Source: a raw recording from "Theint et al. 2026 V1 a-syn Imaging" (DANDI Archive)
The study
The authors inject primary visual cortex (V1) of Thy1-jRGECO1a mice with alpha-synuclein pre-formed fibrils, which seed aggregates like those of Lewy body dementias, or with a control solution, then image the awake mice through a cranial window over the following months.

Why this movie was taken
It is one of many recordings of spontaneous and visually evoked activity, not chosen for what it shows. Here an awake, head-fixed mouse views drifting gratings 1 month after injection; whether it received fibrils or control is not stated. By protocol, gratings in one of 8 directions were shown to the opposite eye for 1 s, with 3 s of gray between; onset times and directions are not in the file. Two-photon imaging, upper layers of V1. jRGECO1a brightens in neurons and their processes when they fire; it does not report aggregates. Left: fluorescence, fixed contrast. Right: same field, dF/F against each pixel's 30th percentile in the clip, 0% (black) to +62% (white), spatially smoothed; faint flickering grain is photon noise. Excerpt of 59.6 s, 150 frames, about 0.4 s apart, each averaging 4 raw frames (10 Hz). Frames are rigidly aligned; motion in depth remains and bleaching is uncorrected. Pixels 1.1 µm.

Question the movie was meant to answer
Which neurons in this field change fluorescence during grating viewing, when, and how strongly?

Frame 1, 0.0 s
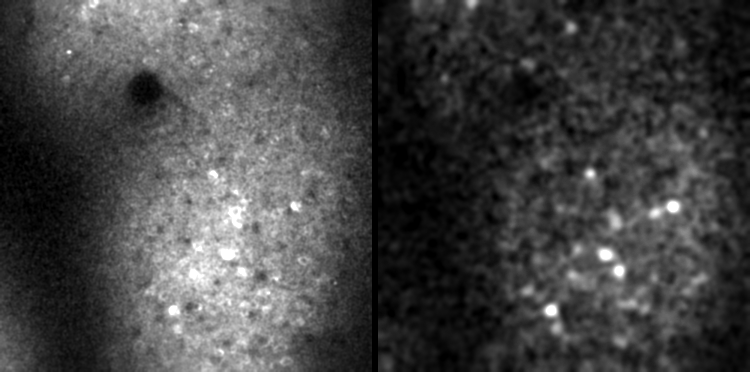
The tissue is the upper layers of mouse V1, where excitatory pyramidal neurons, the main cells expressing jRGECO1a under Thy1, sit in a dense neuropil of dendrites and axons. When a neuron spikes, calcium enters through voltage-gated channels and binds the sensor, which brightens quickly and, in Thy1-jRGECO1a mice, loses half its signal within about 110–180 ms (PMC6181368), so each 0.4 s frame mostly reports firing within itself or just before. In mouse V1, many neurons prefer particular grating directions, while inhibition and high thresholds keep firing sparse; running and arousal also change their gain. The experiment asks which cells the gratings recruit, and whether seeded alpha-synuclein eventually alters that activity.

Labelled somata, some ring-shaped because the sensor is largely kept out of the nucleus, lie in glowing neuropil. The round dark gap is probably a penetrating vessel, and the dim flank probably lies under a surface vessel that absorbs light.

The network is caught in an active episode. Neuropil is about 15% above its low reference, so much of the local dendritic and axonal mesh is engaged, and about two dozen spots rise by at least 20%. About five cells stand far above the rest: an adjacent pair, one soma beyond them on either side, and one nearer the vessel. Their firing began before or at clip onset, and one frame cannot separate a grating response from spontaneous activity.

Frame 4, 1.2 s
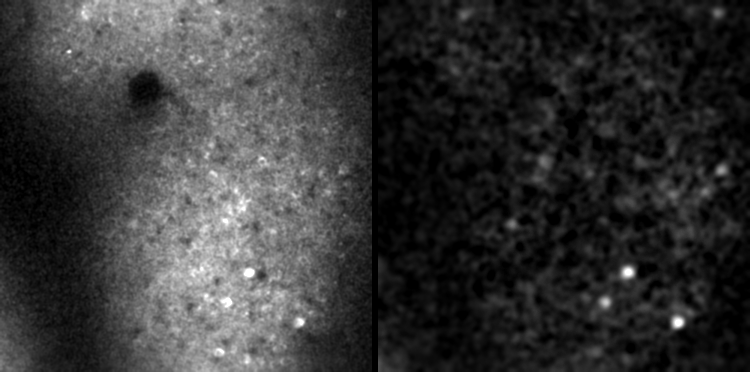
The active set turns over almost completely within about a second. The four strongest cells of the opening frame stop firing, or nearly so: the adjacent pair is already well down by 0.4 s and gone by 0.8 s, and the soma on the vessel side of that group lingers slightly longer before fading. Such falls fit calcium clearance and sensor unbinding after a short burst. Meanwhile a different soma, immediately beside one member of the pair, brightens by 0.8 s and stays bright, a second farther from the vessel climbs from 0.8 to 1.2 s, and a third between their rows joins weakly. A few other cells flash only around 0.4 s.

The neuropil also dims, so shared input to the local dendrites and axons has probably dropped while a few neurons keep firing. That could follow grating offset or a passing arousal change; without stimulus times, neither can be chosen. The steady vessel and landmarks make depth motion an unlikely cause of this staggered swap.

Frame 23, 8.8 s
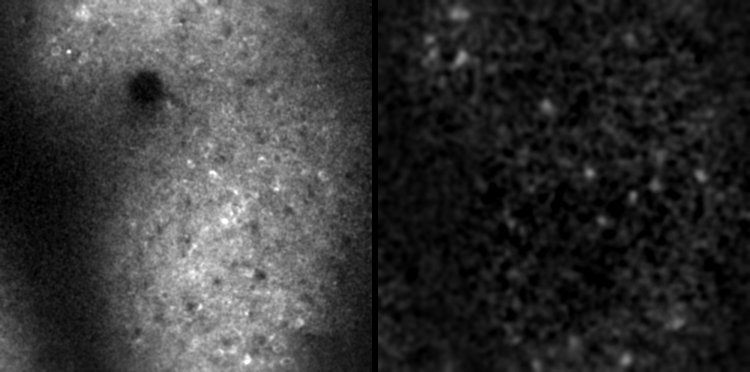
The network keeps handing activity between small groups of neurons while its shared input falls away and returns twice. Neuropil sinks about 3% below its low reference by 2.0 s, climbs from 2.4 to 3.2 s, first far from the vessel, sinks again at 5.6 s and climbs from 6.0 to 7.2 s. The strongest cells from 1.2 s are quiet by 1.6–2.0 s; the one farthest from the vessel then fires afresh at 2.4 s and again at 4.0 s. A cell beside the vessel fires strongly from 6.0 s along with several scattered neurons, and one beyond the vessel stays bright from 6.4 to 7.6 s, probably through continued spiking. Two neurons flare at 8.4 s, and the current frame holds only weak responses.

Some neurons return. The weakest of the three somata highlighted at 1.2 s, and a soma at the edge opposite the dim flank that was also bright then, fire together at 4.8 s, and a mid-field cell active at 2.4 s is active again from 6.0 s.

The neuropil's falls and rises, both about 4 s apart, match the stimulus cycle and hint at shared visual drive, but two cycles could also be coincidental arousal changes.

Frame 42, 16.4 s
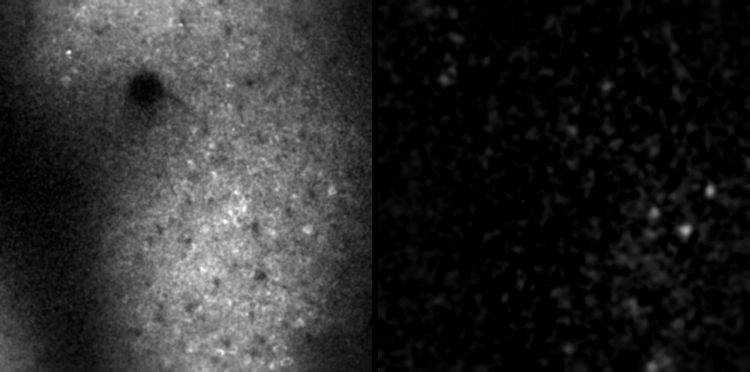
The network passes sparse bursts between mostly different neurons, around one broad rise in shared input and the lulls on either side. At 10.0 s three widely separated somata respond strongly: one at the edge beyond the vessel, one mid-field and one at the opposite edge. By 11.2 s these have faded, and a cell beside the vessel, a mid-field cell and a weaker pair farther away are active. Neuropil then rises about 10–12% from 11.6 to 12.4 s, most strongly beyond the vessel at first, as a cell beyond the vessel and one at the edge opposite the dim flank join; nearly twenty spots are active together. Calcium decay between separate spike bursts explains such turnover.

Some neurons are called back. The opposite-edge cell from 10.0 s is quiet at 11.2 s but nearly alone in firing at 12.8 s. The vessel-side cell from 11.2 s is active again at 15.2 s. The edge soma bright at 1.2 and 4.8 s fires again at 9.2 and 13.2 s, so it has now returned about every 4 s.

Neuropil is low at 9.6 s and again at 14.0 s, when three cells beyond the vessel stay active, recovers by 14.4–16.0 s and falls at 16.4 s, when a small far-flank group fires. Low points at 2.0, 5.6, 9.6 and 14.0 s now make a rhythm near the 4 s stimulus cycle, favouring visual drive over chance arousal changes.

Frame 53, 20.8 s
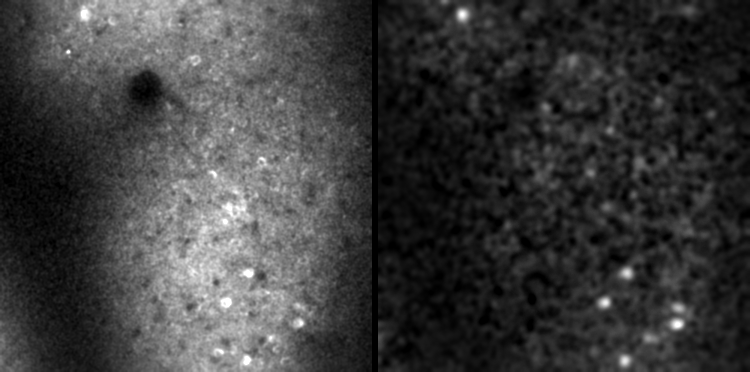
The network moves from a lull with one or two firing neurons into broader recruitment as shared input returns. The far-flank trio from 16.4 s has faded by 17.2 s, when two other somata fire: the edge soma that returns about every 4 s and a cell far from the vessel that also fired with it at 1.2 and 4.8 s. Neuropil reaches its next low at 17.6–18.0 s, while a single strong cell far from the vessel fires from 18.0 to 18.8 s, so individual neurons can burst without a local population rise.

By 19.2 s the neuropil has risen, and it stays raised to 20.8 s. Earlier rises also lasted one to two seconds before a fall near the same point of the 4 s cycle, so this duration fits a recurring visually timed swing, perhaps including a response after the grating ends, without needing an extra arousal change. During this rise one mid-field cell brightens and then fades as another takes over. Now a cluster of at least five somata far from the vessel fires, with one beyond it. One cluster member is the cell that fired at 17.2 s and was silent in between: a spaced return that could be visual but does not establish direction tuning.

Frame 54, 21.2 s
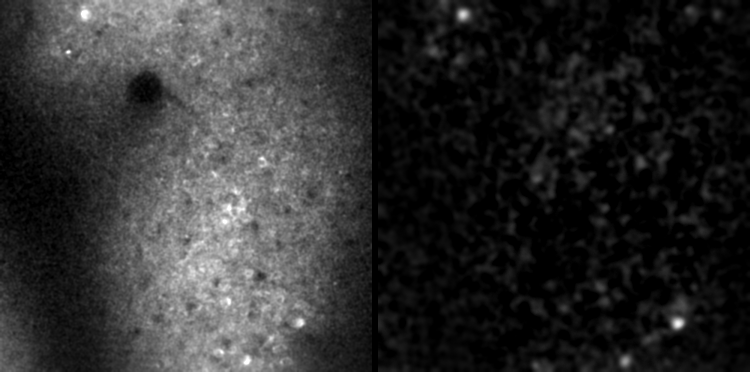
The broader recruitment collapses within 0.4 s, leaving a few neurons active. In the cluster far from the vessel, the two somata nearest mid-field lose about three quarters of their signal or more and one member of the close pair fades. Its partner stays bright, so it probably kept spiking, as did the cell beyond the vessel; a soma near the far edge persists more weakly. The cluster is therefore not a unit: its members were active together at 20.8 s but stop at different times.

The neuropil dims too, from about 10% to 3% above its low reference, so shared input has probably dropped after roughly 2 s. Falls this steep also followed the rises that ended after 0.8, 12.4 and 16.0 s, close to whole 4 s cycles apart, which points to the stimulus cycle. A loss within one frame needs no special cause: with a half-decay near 150 ms, the sensor keeps only about a sixth of its signal after 0.4 s once spiking stops, close to what these two cells show.

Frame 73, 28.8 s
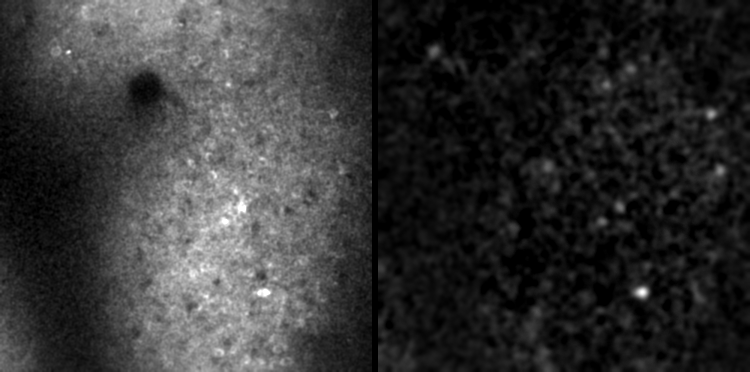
The network passes through successive rises in activity separated by near-silence. The neuron that outlasted its partner at 21.2 s stops by 21.6 s, then fires again weakly from 22.4 to 24.0 s, while the cell beyond the vessel is quiet by 22.4 s. At 22.4 s, neuropil and a trio of somata rise only in the half far from the vessel, so drive can be regional.

Neuropil rises across the field at 24.8 s, with a strongly firing far-flank cell and several others, drops below its low reference at 25.2 s and rises once more at 25.6 s. Almost everything is silent at 26.4 s, a few cells stir at 27.2–27.6 s, and the neuropil is raised from 28.0 s until now. The far-flank cell, the same soma that fired at 1.2, 4.8, 9.2, 13.2 and 17.2 s, returns more weakly, but a different soma dominates. Its many returns near 4 s intervals make visual drive likely, and changing grating directions could explain the changing leaders.

Part of the single-frame rise at 24.8 s and of the present one is not calcium: a small, equal brightening also covers the vessel and dim flank every 4 s, probably stray light from the stimulus screen.

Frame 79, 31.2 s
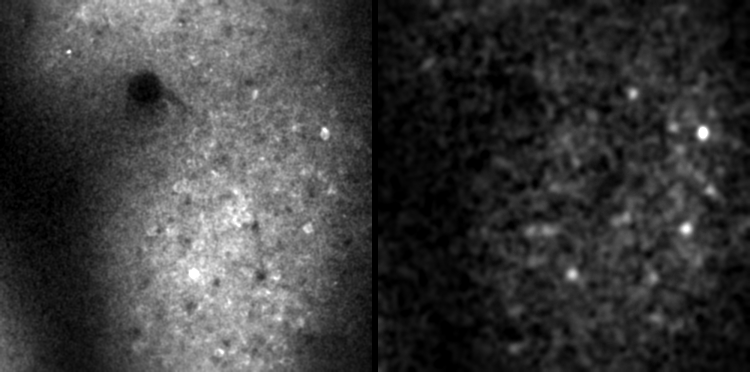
The network falls silent and then restarts within about a second, recruiting neurons one after another. The soma that dominated at 28.8 s is fading by 29.2 s, when two cells at the edge opposite the dim flank still fire; by 30.0 s neuropil is nearly 10% below its low reference and no soma stands out. Two somata at the end farthest from the vessel lead the recovery at 30.4 s. Two others fire strongly by 30.8 s and have partly decayed now, while a cell near the opposite edge takes over with a few weaker partners. Such staggered peaks suggest separate spike bursts riding on shared input.

The neuropil rises to about 11%, mainly in the half away from the dim flank, only about 2 s after its level at 28.8 s. That spacing does not break the stimulus rhythm, because what repeats is a long swing: the falls to low points at 14.0, 17.6, 22.0, 26.4 and 30.0 s lie about 4 s apart, and 28.8 s was the end of one raised phase while 31.2 s is the start of the next. Visual timing therefore remains the better explanation, with arousal perhaps setting how large each rise becomes.

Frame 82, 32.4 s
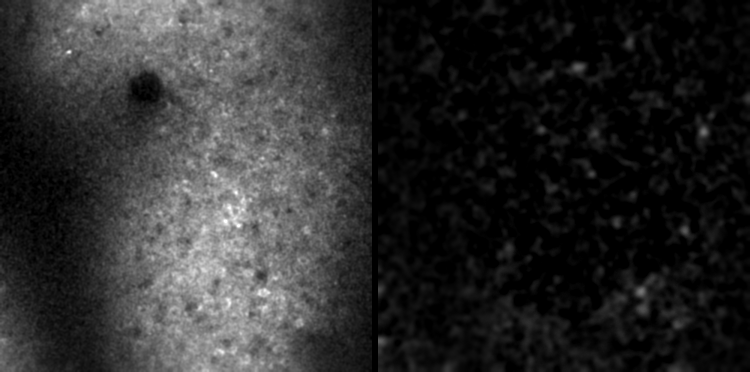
The network's broad recruitment first spreads toward the vessel side, then collapses. By 31.6 s the neuropil has risen across much of the field to about 14% above its low reference, including around and beyond the vessel, where a few somata fire, so shared input probably engages that region later. One cell far from the vessel that was already fading is gone. At 32.0 s the neuropil remains raised mainly in the vessel half, and another soma past the vessel flares. Two neurons near the edge opposite the dim flank stay strong throughout, probably through continued spiking.

By 32.4 s both are only faint and the neuropil is close to its low reference almost everywhere, apart from a weakly raised area farthest from the vessel with a couple of dim cells. Somata and neuropil therefore lose their drive together, and a sensor with a half-decay near 150 ms would show such a stop within one frame. The fall comes at nearly the same point of the 4 s cycle as the earlier ones, so it probably reflects a stimulus-timed withdrawal of input, perhaps inhibition, although inhibition is not visible here.

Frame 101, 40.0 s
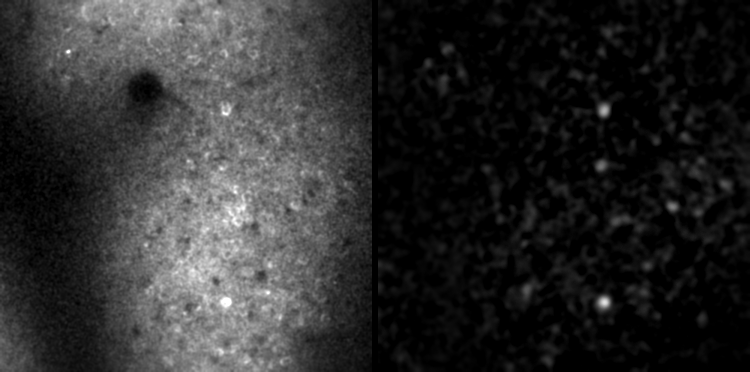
The network drops into a lull as deep as the one at 30.0 s, then restarts with single cells before recruiting a wider set. At 33.6–34.0 s almost every neuron and the neuropil lie at or below their low reference level, the neuropil by up to 10%, about 4 s after the last such fall. One strongly firing soma leads the restart at 34.8 s while the neuropil stays low. By 36.0 s four scattered neurons fire. At 36.8–37.2 s the edge soma that returns about every 4 s fires strongly with a mid-field partner. By 37.6 s a mostly different set, including two at the end farthest from the vessel, fires, and at 38.8 s a neighbour of one 37.6 s cell dominates.

Two neurons active at 36.0 s are quiet at 37.6 and 38.8 s or nearly so, then return at 39.6–40.0 s, the farther from the vessel strongly. Their shared 4 s gap fits visual drive, perhaps through broad tuning if successive directions differed. The silence near 34 s does not argue against it: lows recurring near 4 s intervals are themselves timed like the stimulus, and would arise if each cycle suppresses most neurons after exciting a few.

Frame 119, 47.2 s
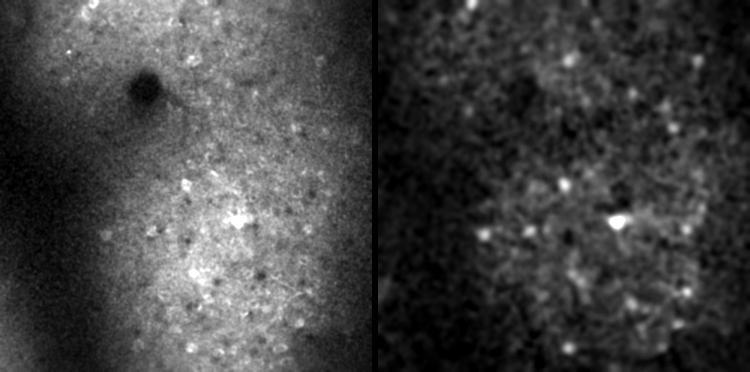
The network falls almost silent twice, then recruits its broadest set of neurons so far. Neuropil rises briefly at 40.8 s as one soma at the end farthest from the vessel starts to fire; by 41.2 s the three main cells from 40.0 s are quiet and that soma fires almost alone, and by 42.0 s it has stopped and neuropil is about 6% below its low reference. Neuropil rises across the field by 43.6 s with a strong burst in the cell beside the vessel, dips at 44.0 s, and rises again at 44.8 s, when cells near the edge opposite the dim flank begin to fire. At 46.0–46.4 s nearly everything lies below its low reference, then by 47.2 s more than a dozen neurons fire clearly as neuropil surges by over 20%, most strongly away from the vessel.

These lows at 42.0 and 46.0–46.4 s continue the sequence of about 4 s set by 30.0 and 34.0 s, and the surge begins at the point of the cycle where earlier rises began, so visual timing explains its onset. Its unusual size may reflect the grating direction or raised arousal, which nothing here reports. The brief brightening at 40.8 and 44.8 s partly includes the stray light that recurs every 4 s.

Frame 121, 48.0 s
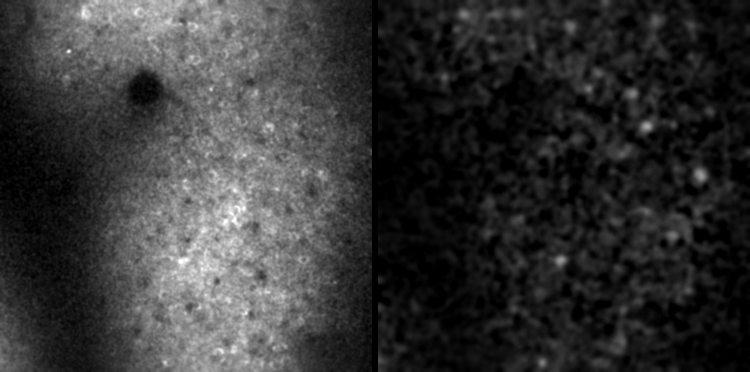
The network's broadest recruitment breaks up within 0.8 s, as neurons stop at different times before shared drive falls away. At 47.6 s the dominant soma has weakened clearly and many of its partners are dim, but a close neighbour, only modest before, fires strongly, and another soma brightens in the group farthest from the vessel. The cell bordering the dim flank stays bright, probably through continued spiking, and neuropil away from the vessel remains raised. By 48.0 s these cells are near their low reference and neuropil has halved to about 7%, leaving only a few modestly active somata, mostly toward the edge opposite the dim flank.

This sensor's signal can largely decay within a frame or two, so the dominant cell probably just stopped spiking. That it fades before the neuropil, while its neighbour rises, shows that each neuron follows its own burst inside a shared swing of input. The swing ends near the point of the 4 s cycle where earlier rises ended, so its end is probably stimulus-timed, with arousal a possible contributor to its size.

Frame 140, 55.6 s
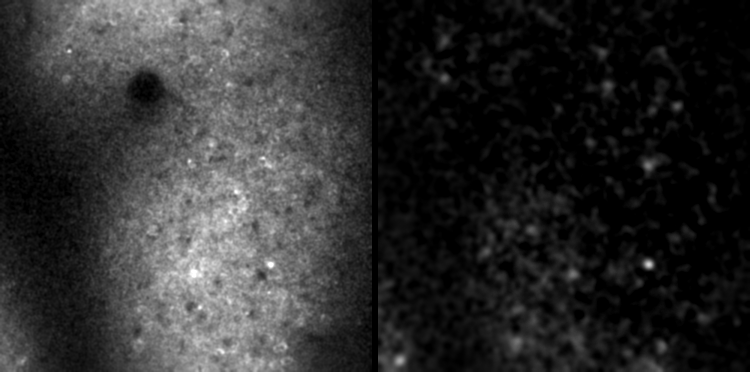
The network sinks into another lull, then recruits largely different neurons in turn, while a few cells are called back on schedule. At 49.2 s neuropil is at or below its low reference nearly everywhere, yet two somata near the edge opposite the dim flank fire, with a weaker third. Neuropil then rises widely from 50.0 to 50.8 s and other cells lead, about twenty of them at 50.0 s; at 52.0 s a soma in the half far from the vessel gives the strongest response and a pair nearer the vessel joins.

The same two edge neurons return at 53.2 s, again with a weaker third, after being quiet at 50.4 and 52.0 s. This is no chance pair of events: the outer one has now fired clearly in about six of every seven 4 s cycles since the clip began, always within the same 0.4–0.8 s, and its partner joins it in most of them. Both are therefore probably visually driven. They fire as neuropil falls, so they follow a selective input rather than the broad rise.

Neuropil is low again at 54.0 s, and a different scattered group fires at 54.4 s. Now another far-half soma dominates, the leader from 52.0 s returns weakly, and neuropil recovers only modestly, mainly near the dim flank.

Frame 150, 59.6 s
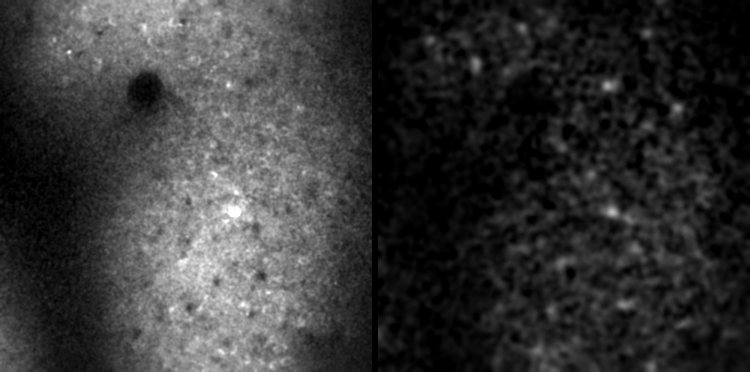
The network passes a mild lull and a deeper near-silence, recruiting neurons one after another between them and to the end of the clip. At 56.4 s the far-half leader from 55.6 s and its partners are quiet. Neuropil rises by 56.8 s, partly through the stray light that recurs every 4 s, and the two recurring edge neurons fire again at 56.8–57.2 s with several scattered cells. By 57.6 s the neuropil has fallen, yet a close neighbour of the 55.6 s leader fires strongly, almost alone. At 58.0 s nearly everything is silent and neuropil lies about 7% below its low reference.

By 58.4 s neuropil is raised again and a soma beyond the vessel dominates. It weakens by 58.8 s as one cell beside the vessel and another mid-field flare, and both are faint now. A different mid-field soma leads, with signal extending to one side, perhaps a dendrite or a neighbour.

The fall at 58.0 s and the rise after it sit where they have sat in most of the fifteen 4 s cycles, so shared input is probably paced by the gratings, with arousal and spontaneous firing adding variation. The edge neurons and the vessel-side cell are probably visually driven too, though without recorded onsets their preferred directions stay unknown.

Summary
V1 pyramidal neurons fire sparsely within a neuropil whose calcium signal pools local dendritic and axonal activity. Over 59.6 s the network passed activity among small, changing sets of neurons while the neuropil rose and fell with a 4.0 s period, matching the stimulus cycle. It was usually raised from about 2.8 s into each cycle (counted from clip start) until 0.8 s into the next, and lowest near 2.0 s. The period carries about a quarter of the neuropil's variance; four other grating recordings share it, and this mouse viewing a black screen five months later did not. In other mouse V1 work, neuropil also follows gratings more reliably than neighbouring somata (PMC5519560).

The broadest recruitment came at 0.0, 11.6–12.0, 31.2–32.0, 47.2–47.6 and 50.0 s, the deepest near-silence at 26.4, 30.0, 33.6–34.0, 42.0, 46.0–46.4 and 58.0 s. Rise sizes vary, perhaps with grating direction or arousal, which is not recorded. The steep falls fit the sensor's short half-decay (110–180 ms in these lines, PMC6181368); landmarks give no sign of a depth shift behind them. Baseline fluorescence fell about 5% in the first 20 s, from bleaching or an active start. The movie says nothing about alpha-synuclein effects.

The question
Largely yes for timing, no for tuning. About 40 of roughly 200 active spots vary with the 4 s cycle more than any matched control spot. About two thirds brighten briefly, about 1.2–1.6 s into the cycle; the clearest is a soma at the edge opposite the dim flank, which exceeds 25% in 12 of 15 cycles and reaches about +90%. The rest, such as the cell beside the vessel on its dim-flank side, are active from about 2.4 s until the next cycle begins. Many other strong cells, such as the vessel-side soma at 6.4 s (about +110%) and the adjacent pair at 0.0 s, fire irregularly. Strong peaks exceed the +62% display ceiling.

A small brightening, equal over vessel and dim flank, recurs about 0.8 s into every cycle. It is probably light from the screen, so the brief cells probably respond to the grating and the later ones to its end or to the gray screen. The reverse assignment is not excluded. Direction tuning cannot be assessed.

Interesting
1. Neuropil and somata can dissociate. The brief edge cells fire just as the neuropil falls, as at 49.2 and 57.2 s, and one soma fired alone at 18.0 s. Perhaps the grating excites a few neurons while inhibition or loss of input quiets most of the mesh, which then rebounds. I am confident of the timing, not the mechanism. Recorded stimulus times with interneuron imaging or voltage imaging would test it.

2. Some neurons recur together. The two edge cells share their moment in most cycles, so common visual timing is enough to explain them. Two members of the 16.4 s far-flank group were active again at 31.2 s, one weakly; they could share tuning or belong to an ensemble, with low confidence. Longer recordings with grating directions and shuffled controls would separate these.

3. A tiny punctum beyond the vessel stays at least twice as bright as its surroundings in every frame without clear calcium transients. It may be sensor accumulated in lysosomes, as reported for Thy1-jRGECO1a lines (PMC6181368), or lipofuscin. I am sure it persists but unsure what it is. Spectral imaging, non-expressing littermates and LAMP1 staining would separate these.

